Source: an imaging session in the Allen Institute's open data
# A motor cortex that lapsed into lulls

A thirsty mouse was given a water spout driven by one neuron in its motor cortex. The spout arrived on 119 of 138 trials, which looks like mastery. Yet the neuron drove it no better at the end than at the beginning. Its resting fluorescence was enough to make the spout creep forward, so for the first half of the session water usually came even if the mouse simply waited.

The circuit's activity changed nonetheless. When the task became hard, the cells around that neuron went from nearly continuous activity to long shared lulls, broken by surges around the reward. Over the 25 minutes, they also stopped reacting when the spout was pulled away. One cell with no control over the spout acquired a large response at the start of licking. These changes accompanied a shift in how the mouse waited and drank, and none of them measurably improved its control.

## The circuit and the task

Layer 2/3 of motor cortex is a recurrent network that combines sensory and thalamic input and feeds the layer 5 neurons that carry commands out of cortex. A brain-computer interface gives one of its cells, the conditioned neuron, a direct effect on the world. In a closely related task, Daie and colleagues (2026, bioRxiv preprint) found that mice raised the conditioned neuron's activity about 2.2-fold within 40 trials, while most surrounding cells changed little.

Here, 22 hand-picked cells were imaged by two-photon microscopy at 58 frames per second, 150 µm deep in the primary motor cortex of a 12-week-old male. One was the conditioned neuron; the other 21 are called its neighbours. The mouse carried a Cas9 transgene, but the records name no gene edit, calcium indicator or cell type, and do not say how much training it had had.

After 104 seconds of imaging at rest, the task began. Each trial opened with a sound cue and the spout 7 mm from its goal. The spout advanced at a speed proportional to the neuron's fluorescence above a threshold. If it arrived within 10 seconds, a lick released water. At least three seconds later the spout withdrew, and the next cue followed about 0.7 seconds after that. After a success, withdrawal also had to wait for the neuron to be briefly quiet. The rule was made harder twice, at about trials 15 and 78, cutting the speed earned by a given signal to 58% and then 43% of the easy setting.

Activity below is fluorescence as a percentage above each cell's quiet baseline. Early, middle and late mean successive blocks of 46 trials.

## The spout came even when the neuron idled

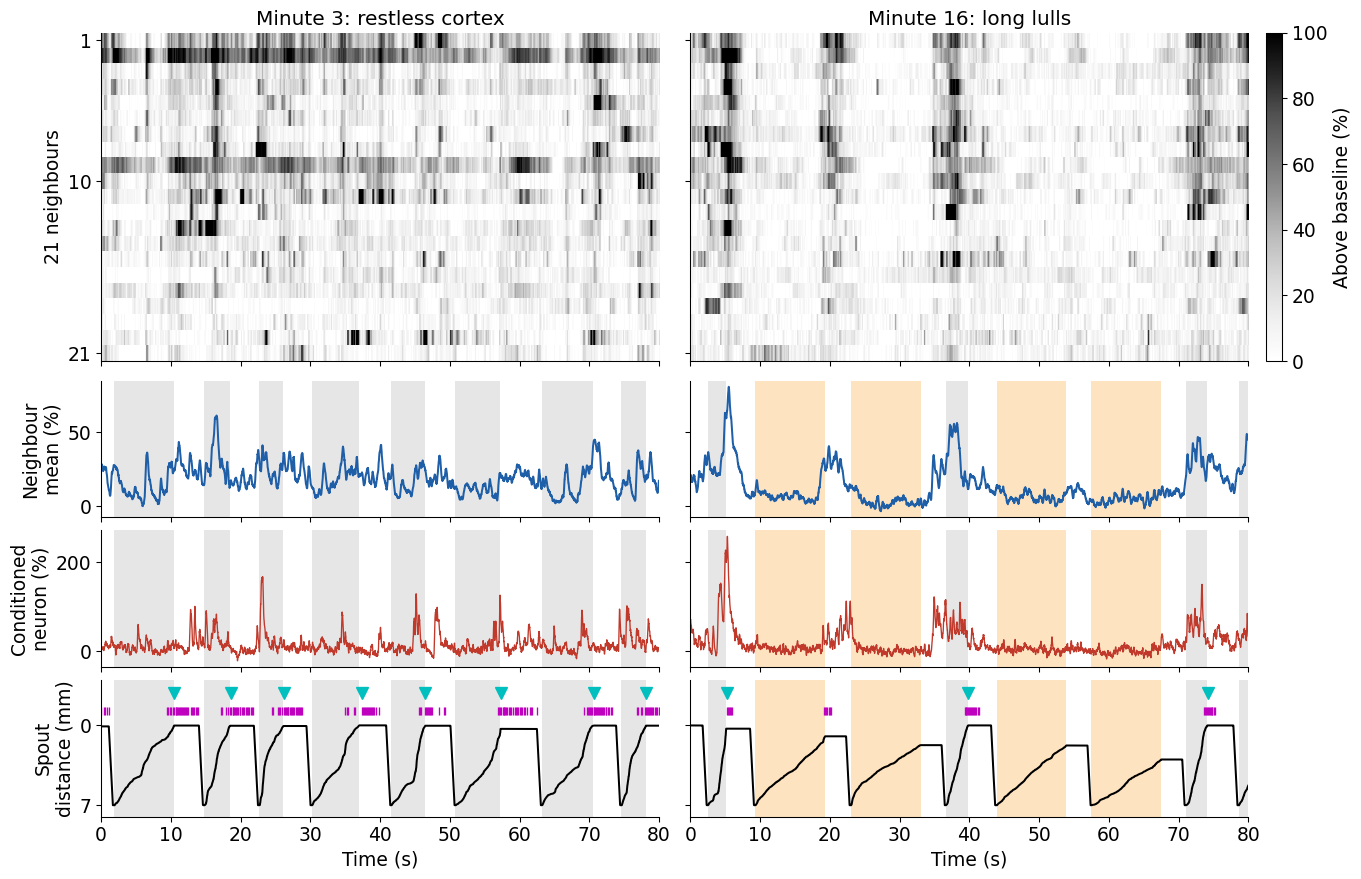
The figure shows an early stretch of the session and a later one chosen for its run of misses. Grey bands are successful trials, orange bands are misses, ticks are licks and triangles are water. During the misses the conditioned neuron is almost flat, yet the spout slides steadily closer.

The threshold lay about 8% below the neuron's quiet baseline, and its signal exceeded that threshold 87% of the time. Daie and colleagues had set theirs higher, at the neuron's median at rest. Here, fluorescence between bursts accounted for 53 to 70% of the spout's travel, depending on how strictly quiet is defined. An idle neuron would deliver the spout in 4 to 6 seconds under the easy rule, 8 to 10 under the medium rule and 10 to 14 under the hard one. Thirty successes contained no clear burst at all, although weaker firing may have contributed. Bursts did help: successes with one took a median of 4.8 seconds, against 7.1 without.

Waiting therefore nearly always paid for the first 13 minutes, during which 75 of 77 trials succeeded. Afterwards 44 of 61 succeeded, including only about 40% of those without a burst. For the first half of the session, a burst mostly changed when water came and seldom whether it came. That is probably a weak teaching signal for a circuit that must single out one cell.

## The conditioned neuron gained no control

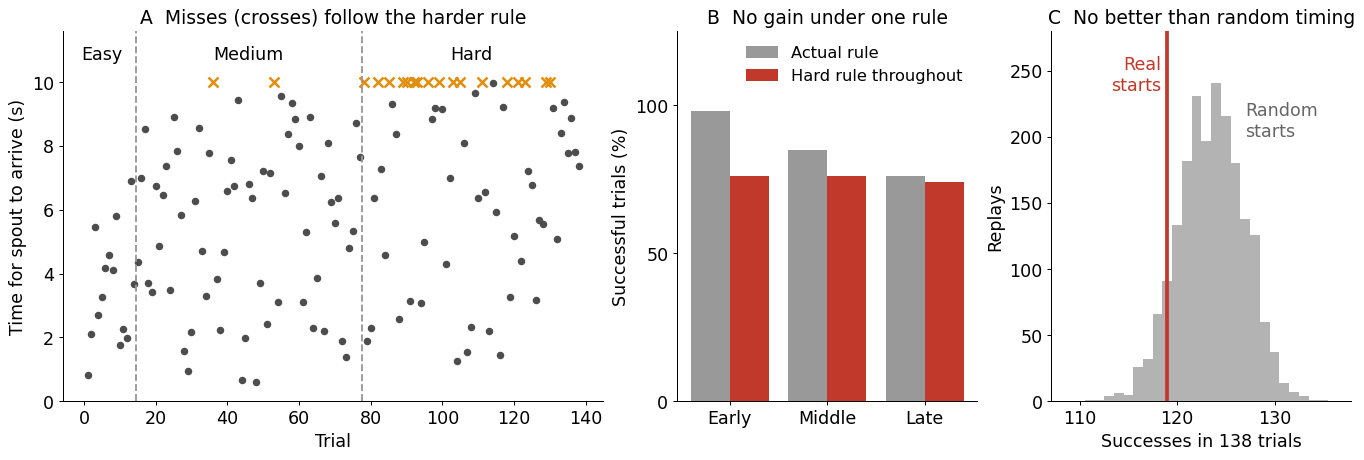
The fall in success reflects the harder rule (panel A). Replaying the neuron's recorded activity through the rule reproduces 136 of the 138 real outcomes, so different periods can be compared on equal terms. Had the hard rule applied throughout, the neuron would have won 35, 35 and 34 of the early, middle and late trials (panel B). Its rate of bursts, defined as rises of at least 60 percentage points within 0.15 seconds, was 11.4, 10.7 and 9.9 per minute.

Nor did it save its bursts for when they counted. Trials filled 56% of the time and contained 51% of the bursts. Trials started at random moments would have produced about 124 successes, with a 95% range of 117 to 130, against the real 119 (panel C), although most real trials had to follow a quiet moment. The neuron burst more often at rest before the task, 17 times a minute, and that activity would have met the hard rule from 97% of starting points. The rest period was short, however, and the cell may have been chosen for being lively in it.

Two results point the other way. The neuron's activity in the first second after the cue rose from 25% early to 36% late (p < 0.001 for the trend). Its activity in the last second before the spout arrived rose from 34% to 51%. The second rise is expected without learning, because a harder rule demands more activity to finish. The first may be the beginning of an adjustment, but it was not unique: seven neighbours showed trends at least as consistent. It was also too brief to win measurably more trials.

## One shared state set the odds of a burst

The cells rose and fell together. All 231 pairs were positively correlated during the task, with a mean of 0.35, and a single common pattern carried 40% of the variance. Part of this is probably background light from surrounding axons and dendrites, since subtracting a rough estimate of it about halves the correlation. No cell stood entirely apart: all 22 were more active around reward than at random times. Pairs that were closely coupled at rest stayed so in the task (a correlation of 0.76 between the two patterns of coupling), so this pattern was present before the day's conditioning began.

Within it, cells differed widely. Sharp events occurred from 0.3 to 13 times a minute, with a median of about 3. Three cells mostly waxed and waned smoothly over seconds, as continuously firing interneurons might, although their identity is unknown. The conditioned neuron was among the most eventful. Its isolated bursts averaged about 110 points in height and fell by half in a third of a second. They tended to cluster, with 43% of intervals shorter than two seconds, where random timing would give about 30%.

The conditioned neuron burst 3.8 times a minute when its neighbours had just been in the quietest quarter of their range, and 20 times a minute when they had been in the busiest. Before an isolated burst, the neighbours had already completed about 40% of their own accompanying rise. They also led on the 32 occasions with no licking nearby.

The likeliest explanation is a common input that lifts many cells towards threshold, with the conditioned neuron firing on some of the crests. Movement and arousal are known to account for much of the activity across mouse cortex (summarised by Vickers and McCormick, 2024, eLife). Neither body movement nor pupil size was available here, so the source of the input remains a guess.

## Lulls came with the hard rule, and filled the misses

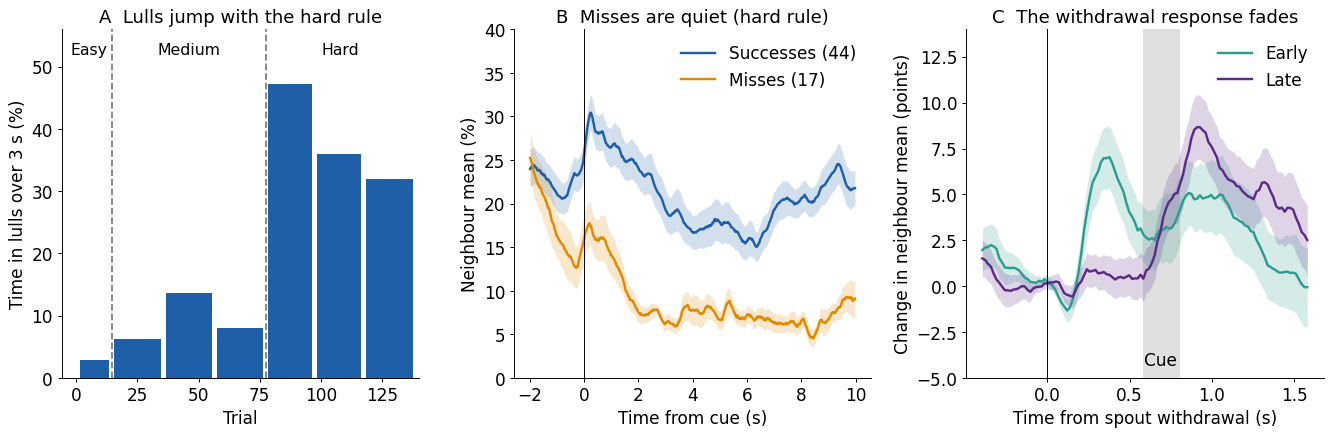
The neighbours' average activity barely changed over the session, from 20% early to about 19% late. Its distribution in time changed greatly. Lulls, meaning more than three seconds with the neighbours' mean below 12%, filled 6% of the early period, 23% of the middle and 37% of the late. The longest lasted 20 seconds. Allowing for slow changes in baseline leaves a rise from 12% to 34%, and leaving out the three smooth cells leaves a rise from 9% to 26%.

The rise was largely a step (panel A). Lulls filled 8% of the time before the hard rule and 47% during its first 20 trials, easing to 32% by the end. They were not a new state, having filled at least a fifth of the rest period before the task.

The lulls tended to fall in the middle of trials, just when activity would have been useful, and covered about three quarters of the time in missed trials. During misses the neighbours sank to about 7%, compared with 32% in the second after a reward. That is about as quiet as they were in the last half minute of imaging, after the task had stopped. When a trial timed out, no cell responded detectably in the next second.

Under the hard rule, the neighbours foretold the outcome (panel B; shading shows standard errors). One to three seconds after the cue, they averaged 23% on successes and 8% on misses. A randomly chosen success had the higher value in 86% of comparisons with a miss. Quick rewards inflate that figure, but it was still 77% among trials lasting more than five seconds (p = 0.002). The neighbours added nothing to what the conditioned neuron's own activity foretold, as expected if they shared its state. Activity before the spout withdrew did not reliably predict the outcome, so the difference emerged around the start of each trial.

Meanwhile the mouse licked less. Its first lick came with the spout 1.3 mm from the goal early and 0.5 mm late. Its licks in the three seconds after water fell from a median of 15 to 8, and bouts of licking shrank from a third of its time to a tenth.

The lulls probably mark a mouse sitting still. Slower trials left more room for quiet, but that is not the whole cause: two to five seconds into a wait, lulls filled 18% of the time before the hard rule and 56% under it. The mouse may have kept to a habit of waiting, but the lulls grew just when waiting stopped paying, which fits discouragement or fading thirst at least as well. This session cannot separate those causes. Whatever the cause, the state that accompanied waiting was the one in which the conditioned neuron was least likely to fire.

## The cells stopped answering the spout's retreat

Early in the session, withdrawal of the spout drew a brisk response, which began after about 0.2 seconds and peaked near 0.35 seconds (panel C above). The neighbours rose by 5.6 points on average, and 14 of the 22 cells responded significantly. By the late period the response was 0.8 points and no cell responded significantly (p < 0.001 for the decline). The loss was clear after successes; misses were too few and variable to judge.

The early mouse was often still licking when the spout left, so the response might have reflected an interrupted drink. But it was present on the 11 early trials with no recent lick, at 9.5 points, and the decline survived allowing for licking. Nor had the cells become unresponsive. In the late period 12 of them, including the conditioned neuron, responded around the cue a moment later.

It is tempting to say that the response moved from the end of one trial to the start of the next. The evidence is firm only for the loss, because an early cue response could have been hidden in the tail of the withdrawal response. The simplest reading is habituation to the sound or touch of the retreating spout, or the fading of a flinch that it provoked.

## Licking parted the conditioned neuron from its neighbours

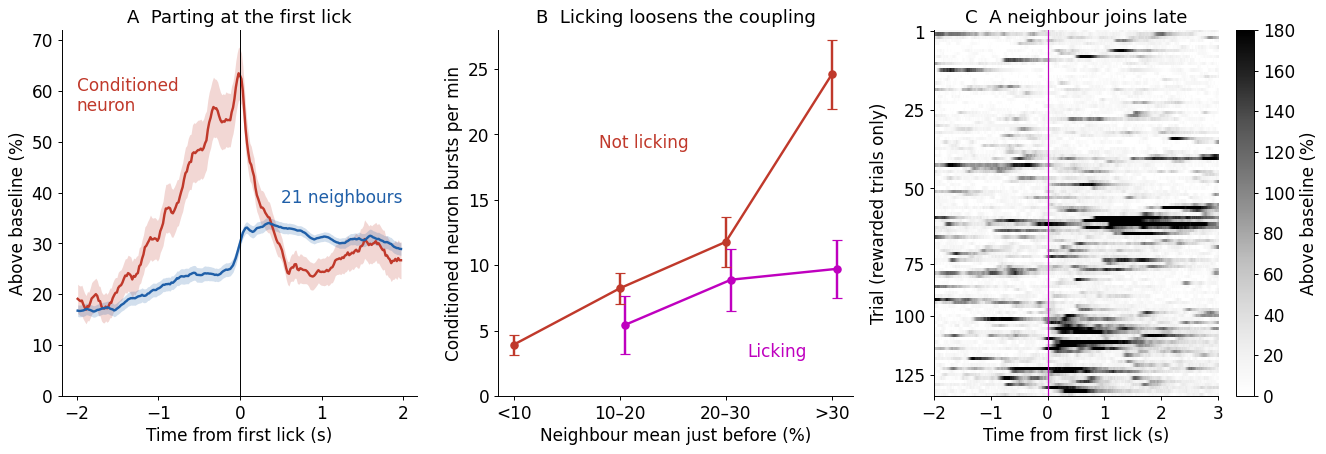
Across 112 rewarded trials, 15 of the 21 neighbours stepped up at the first lick. The conditioned neuron was the only cell that fell significantly, by 17 points (panel A). The neighbours' rise was tied to the tongue more than to water: the first lick usually came before the spout had arrived, and unrewarded bouts of licking also raised activity.

The conditioned neuron's climb before the lick is partly built into the task, because its bursts bring the spout within reach. Most of the fall afterwards is equally inevitable. But it went further than usual. About two thirds of a second after the first lick, the neuron stood at 25%, against 35% after matched moments of equally high activity without licking (p < 0.001).

Licking also loosened its tie to the shared state (panel B). When the neighbours were above 20%, the neuron burst 19 times a minute if the mouse was not licking and 9 times a minute if it was. That is a ratio of about 0.5, with a 95% interval of 0.3 to 0.7. Five neighbours showed a similar halving or more, whereas four had at least twice as many events during licking.

Tongue movements can shift the brain and dim a cell, but when this neuron was already quiet before the first lick, it brightened slightly afterwards. Nor was it silenced: over the whole session it burst about as often during licking as at other times, 9 against 10 times a minute. It simply failed to join the extra activity that came with drinking. The active state thus seems to have at least two forms. One guess is that the conditioned neuron belongs with cells involved in postural or limb movements, which drinking does not recruit.

## A cell with no control acquired a lick response

One neighbour, singled out here as the most striking case, grew greatly at the first lick (panel C above). Its activity just after that lick rose from 18% early to 38% in the middle and 88% late, while the neighbours as a group went only from 29% to 37%. The cell had already been active during some bouts in mid-session, but later in the bout. Its prompt response came largely as a step near trial 100, about 18 minutes in. Before then, the cell exceeded 50% on 13 of 87 rewarded trials; afterwards it did so on 17 of 25. Several other cells showed smaller increases.

The tissue shifted sideways by about 2 µm at around the same time, but the cell does not seem merely to have drifted into view. Its baseline changed by about 5%, and its largest signals away from licking were about the same size early and late. The growth also survived allowing for the shared signal, estimated brain position and the delay between lick and water. Water was not required, since the cell responded on 5 of 10 late unrewarded bouts.

Its new activity came too late in the trial to help, and it had no link to the spout in any case. Firing repeatedly near reward could have strengthened its inputs. Alternatively, the mouse may have adopted a new posture or a more vigorous first lick. It did lick faster at the start of late bouts, about five licks in 0.6 seconds against four early on, although most of that quickening came before the step. Either way, this cell's response grew severalfold within minutes although reward did not depend on it.

## How far this reaches

These are 22 selected cells from one mouse on one day. Their signals include light from surrounding axons and dendrites, which inflates correlations and the number of cells that seem to respond. Brain motion, estimated once a second, could account for a fifth to a quarter of the variance in the neighbours' mean, although the contrast between waiting and reward held at every estimated depth. The smaller lick responses are the most exposed to these problems. The large bursts and the spout's behaviour are the least.

The session does not contradict reports of rapid single-neuron learning. It shows a case in which reward at first seldom required such learning, and in which the conditioned neuron went on following the state of its network. Making the rule harder midway was followed by more lulls and no more bursts. If the easy start was to blame, a threshold above the neuron's resting level from the first trial should favour bursts after the cue. That prediction remains untested.

